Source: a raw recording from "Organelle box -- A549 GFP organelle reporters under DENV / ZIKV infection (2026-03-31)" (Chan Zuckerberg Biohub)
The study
Live A549 human lung adenocarcinoma cells, each well carrying one GFP-tagged organelle marker, were imaged in 3D every 6 hours on a spinning-disk confocal in two uninfected wells, one Dengue-infected well and one Zika-infected well per marker.

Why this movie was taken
It is one field of the uninfected control (well A2), one of 17 uninfected fields with this marker, for comparison with 9 Dengue and 9 Zika fields. It was not chosen for what it shows and may be uneventful. Left panel: GFP-tagged TOMM20, marking the mitochondrial outer membrane, as a maximum projection that may not span the cells' whole depth; gamma 0.7, fixed contrast, brightest parts can saturate. Right panel: label-free phase of the same field, one plane, reconstructed from brightfield. No nuclear, membrane or infection channel is shown. Only 4 frames, at 0, 6, 12 and 18 h after the first frame; 0.352 µm per pixel. Cells can move, divide or detach unseen between frames. Bleaching, drift and focus are uncorrected. Fields of one well may overlap and are not independent replicates.

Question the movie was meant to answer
Without virus, do the distribution, shape and brightness of the TOMM20 signal, and the number, shape and arrangement of the cells, change over 18 h, and if so how?

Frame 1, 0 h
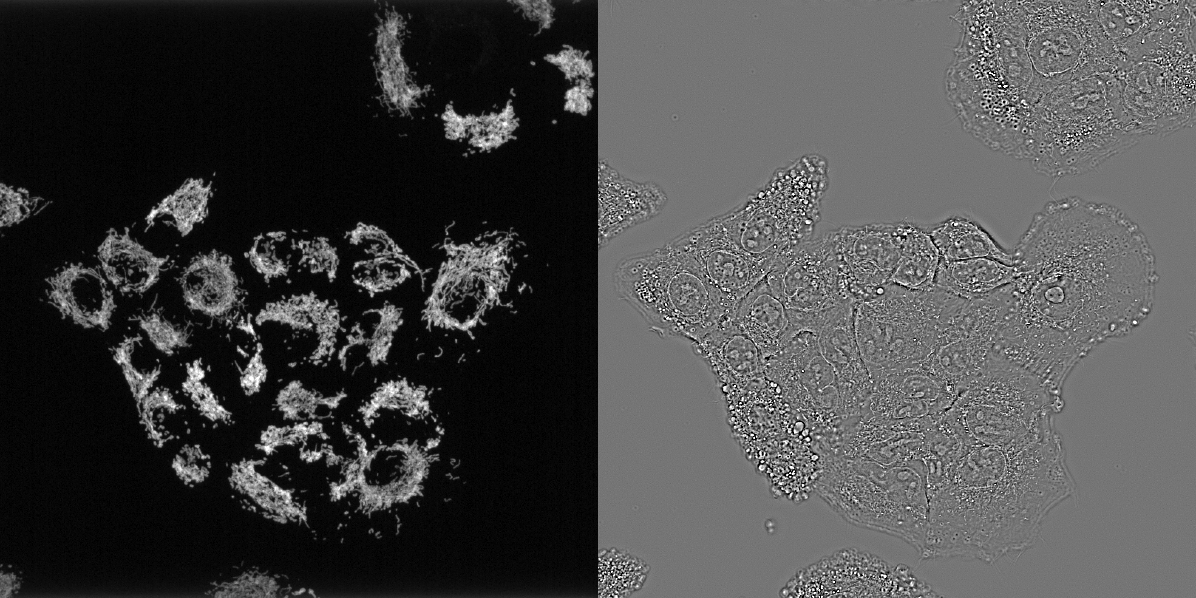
These A549 cells, derived from a lung adenocarcinoma, grow as cohesive epithelial islands. Their mitochondria carry GFP-tagged TOMM20, a receptor of the outer-membrane complex that imports proteins made in the cytosol. The tag therefore reports where mitochondria are and how they are shaped, not their membrane potential or respiration. In mammalian cells generally, motors move mitochondria along microtubules while fusion and fission set their length. Dengue and Zika viruses can disturb that balance, so this uninfected field shows how much the organelles and colony change through ordinary growth, movement and division.

At the start, one island of roughly twenty cells lies among parts of others, with open substrate around them. Most cells gather their mitochondria around the nucleus, as rings or one-sided crescents, leaving the periphery sparse. Organization already varies: some cells hold long, aligned filaments, others short rods and granules, probably reflecting different fission–fusion balance, though dense overlap in projection can hide connections. The large cell at the free edge has spread a broad, thin lamella, yet its mitochondria remain mostly near the nucleus, with a few isolated ones beyond. Several edge cells are packed with refractile granules, perhaps lipid droplets or vacuoles. Nuclei with nucleoli are visible, and no cell is clearly rounded for mitosis.

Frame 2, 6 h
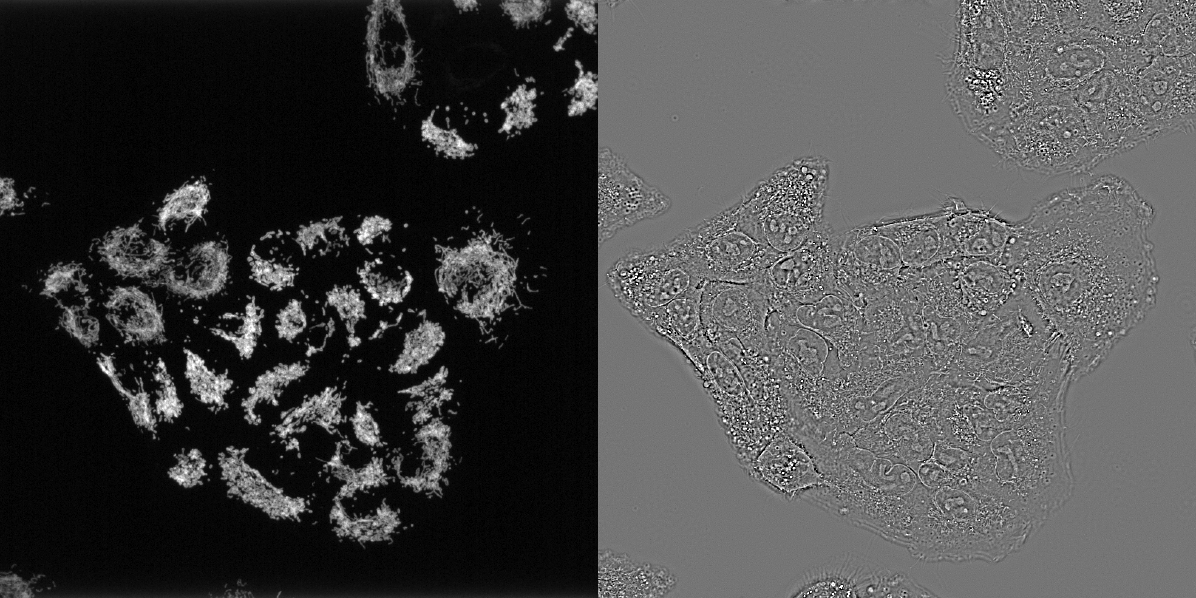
The island is becoming more crowded, probably through proliferation: about 22 distinguishable mitochondrial clusters have become roughly 27 within a similar footprint. At its pointed tip, one nucleus with a large mitochondrial ring is replaced by two closely spaced nuclei with smaller clusters, fitting a division during the gap. Mitosis itself was not caught, and cells rearranging or clusters splitting could also raise the count.

Many interior cells now hold compact clusters of rods and granules, and the long aligned filaments in the upper-edge pair are gone, while cells near the tip keep filamentous rings. Recent division, crowding or a shift toward fission could contribute; sampling every six hours cannot separate these. The large edge cell keeps its lamella but draws its mitochondria into a rounder network around the nucleus.

TOMM20 brightness shows no clear island-wide change. The edge cells richest in refractile granules now show fewer, perhaps through consumption, redistribution or movement out of the phase plane.

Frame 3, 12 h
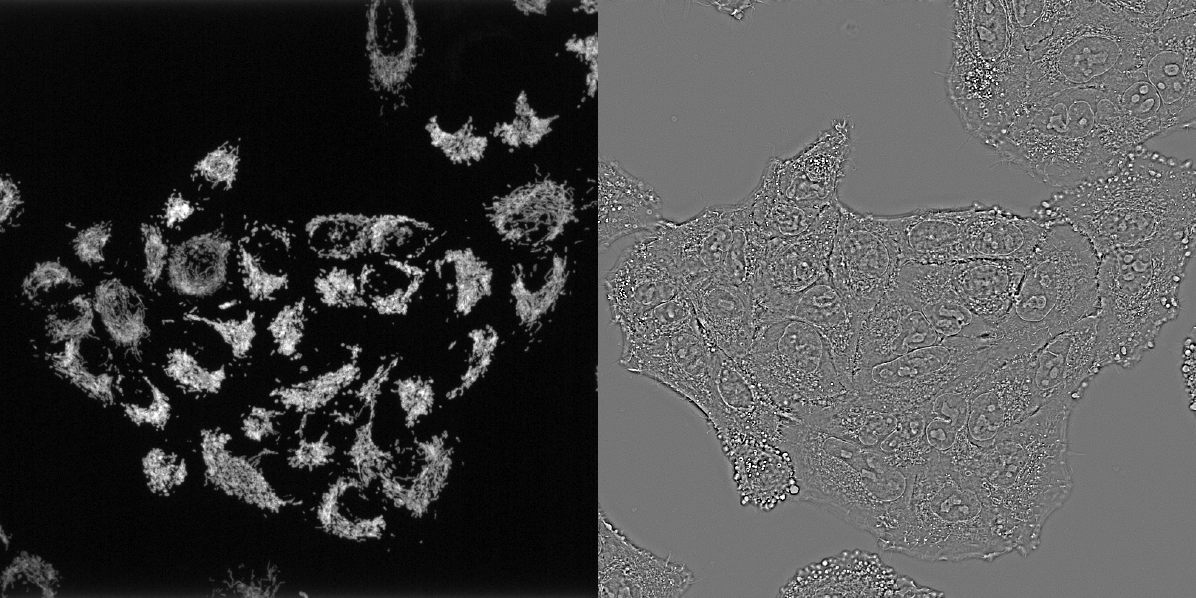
The island keeps filling, probably through proliferation and spreading: separable mitochondrial clusters rise from about 27 to just over 30, and cells now cover about 62% of the field, up from 55%. At the free edge, the large cell with one filamentous ring has been replaced by two neighbouring cells with similarly filamentous networks. Two more sites fit the same reading: the granule-rich cell at the upper protrusion now has two nuclei with two bright clusters, and a dim cell in the left interior has become two close nuclei with compact, brighter clusters on opposite sides. These fit divisions during the gap, though arriving neighbours cannot be excluded.

The broad lamella has been remodelled into a narrower margin studded with rounded beads, perhaps blebs or retraction remnants, and these cells now reach the adjacent island. Beads are not new here: small ones lined the lamella at 0 h, and the granule-rich cell at the lower-left margin was beaded at 0 h, less so at 6 h, and is beaded again. Free edges therefore seem to gain and lose beads over hours without added virus.

Mitochondria remain perinuclear. Two neighbouring cells along the upper edge, not clearly the earlier pair, hold thin, open rings, while many interior cells keep compact granular clusters, so cell shape and crowding probably influence organization alongside fusion and fission. TOMM20 shows no uniform brightening or dimming; compact clusters look brighter partly because mitochondria overlap in projection.

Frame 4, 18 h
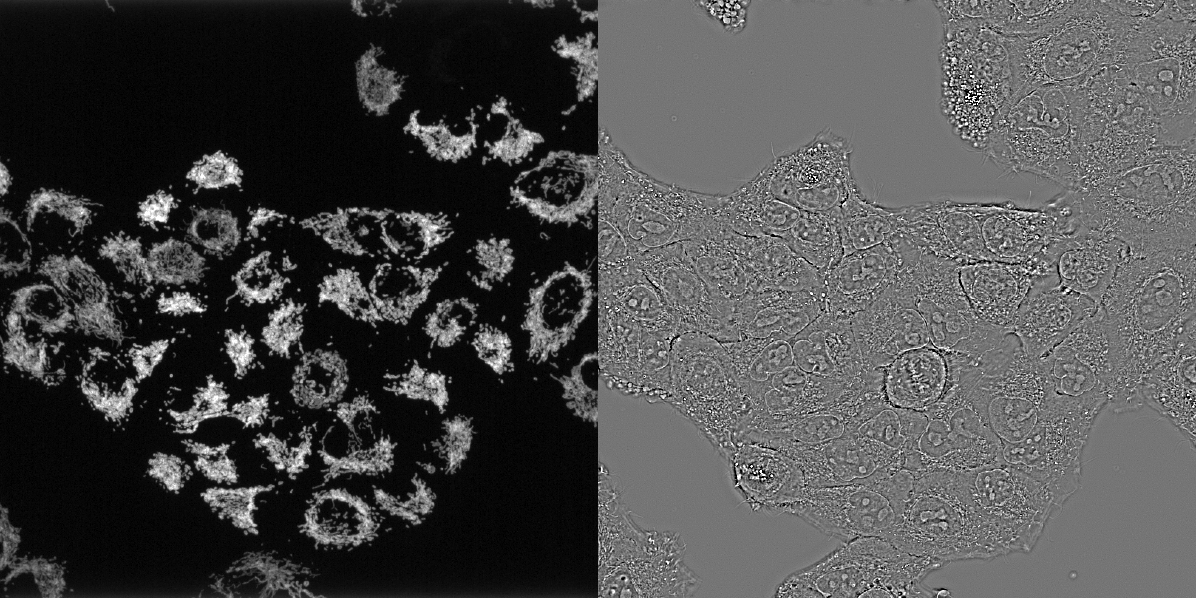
The cells are joining into a more continuous epithelial sheet, now covering about 68% of the field: gaps to the islands on both sides have largely closed and the island below has made contact, probably through spreading, migration and proliferation. The former free-edge pair shows no beaded margin where neighbours now meet it, and both cells hold broad, filamentous perinuclear rings. Contact cannot be the only reason beads disappear, because the granule-rich lower-left cell and the lower island have also lost most of theirs while still bordering open substrate.

Division continues. A central cell has rounded up with a sharp phase outline, its nuclear envelope and nucleoli are no longer distinguishable, and a band of short, bright bars crosses its middle, as expected of condensed chromosomes gathering on a metaphase plate. This is very probably mitosis, though no DNA marker confirms the stage. Its mitochondria form a shell of short, curled pieces around the cleared centre, fitting the fragmentation known in mammalian mitosis [PMC8595210]. The shell looks dimmer than neighbouring clusters, perhaps because mitochondria spread through a taller cell. One dim, filamentous cell near the left interior has apparently become two adjacent cells with similarly dim networks, as if daughters inherited its TOMM20 level, although tracking across six hours is uncertain.

Elsewhere, granular crescents and open rings coexist, and TOMM20 shows no uniform change. Over 18 h, this uninfected field therefore changes mainly in crowding, contacts and cell-by-cell mitochondrial arrangement. Such variation must be allowed for before attributing differences to virus.

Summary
In these A549 cells, TOMM20 marks mitochondria, which stay mostly around the nucleus while the epithelial island grows and reorganizes. At 0 h, one island of about twenty-five nuclei, with open substrate around it, holds mitochondria as rings, crescents, filaments or granules. By 6 h, separable mitochondrial clusters rise from about 22 to 27, and a nucleus at the pointed tip has been replaced by two, fitting an unseen division. By 12 h, just over 30 clusters are present; one cell has been replaced by two at the free edge, at the upper protrusion and in the left interior, and the free margin is narrower and strongly beaded. By 18 h, the island has joined its neighbours on both sides and below, most beads are gone, and a rounded central cell with a band resembling condensed chromosomes carries a shell of short mitochondria, very probably in mitosis. Proliferation, spreading and migration together probably explain the filling. Mitochondrial networks change cell by cell, plausibly through motor transport, fusion, fission and cell shape, but no shared shift appears.

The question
Mostly answered for this field. TOMM20 stays mainly perinuclear. Mean signal within mitochondria changes by only about 3% over 18 h, and mitochondria fill a near-constant fifth of the cell area (21–23%), so signal grows with the cells rather than brightening. Individual networks do change: long aligned filaments in the upper-edge pair at 0 h are gone by 6 h, and thin open rings occupy that edge at 12 h. Cells cover about 52%, 55%, 62% and 68% of the field in turn, and become more crowded and better connected. Cluster counts probably overstate growth, because clusters also split; nuclear outlines rise more modestly, from roughly 25 to 32 by 12 h. Two other uninfected fields, one from each well, also fill with steady brightness. Exact cell numbers, lineages and division times remain uncertain without nuclear or membrane markers and with six-hour gaps, and small changes could be hidden by overlap in projection, bleaching or focus.

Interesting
1. Dim, finely filamentous networks, about half as bright, sit beside bright, granular ones throughout. Two adjacent dim cells at 18 h may be daughters of one dim cell, yet a dim cell at 6 h seems to yield two brighter, more compact daughters at 12 h. TOMM20 level may be inherited, while packing in projection also alters apparent brightness. The contrast is clear; the lineages and link are uncertain. Nuclear tracking, with TOMM20 normalized to a second mitochondrial marker, would test this.

2. Refractile granules concentrate in some edge cells: in several at 0 h, and along one edge of the neighbouring upper-right island in all four frames. Free-edge cells might store more lipid or form vacuoles. The enrichment is fairly clear, its cause a guess. Neutral-lipid and lysosome dyes, compared between edge and interior cells, would help.

3. Margin beads come and go: several edges carry them at 0 h, fewer at 6 h, many at 12 h and few at 18 h. The free-edge pair loses them as neighbours meet it, but the lower-left cell loses them while still free, so contact is not required. Cycles of blebbing or retraction are a guess. Minute-scale membrane and actin imaging, with contractility inhibited, would test it.

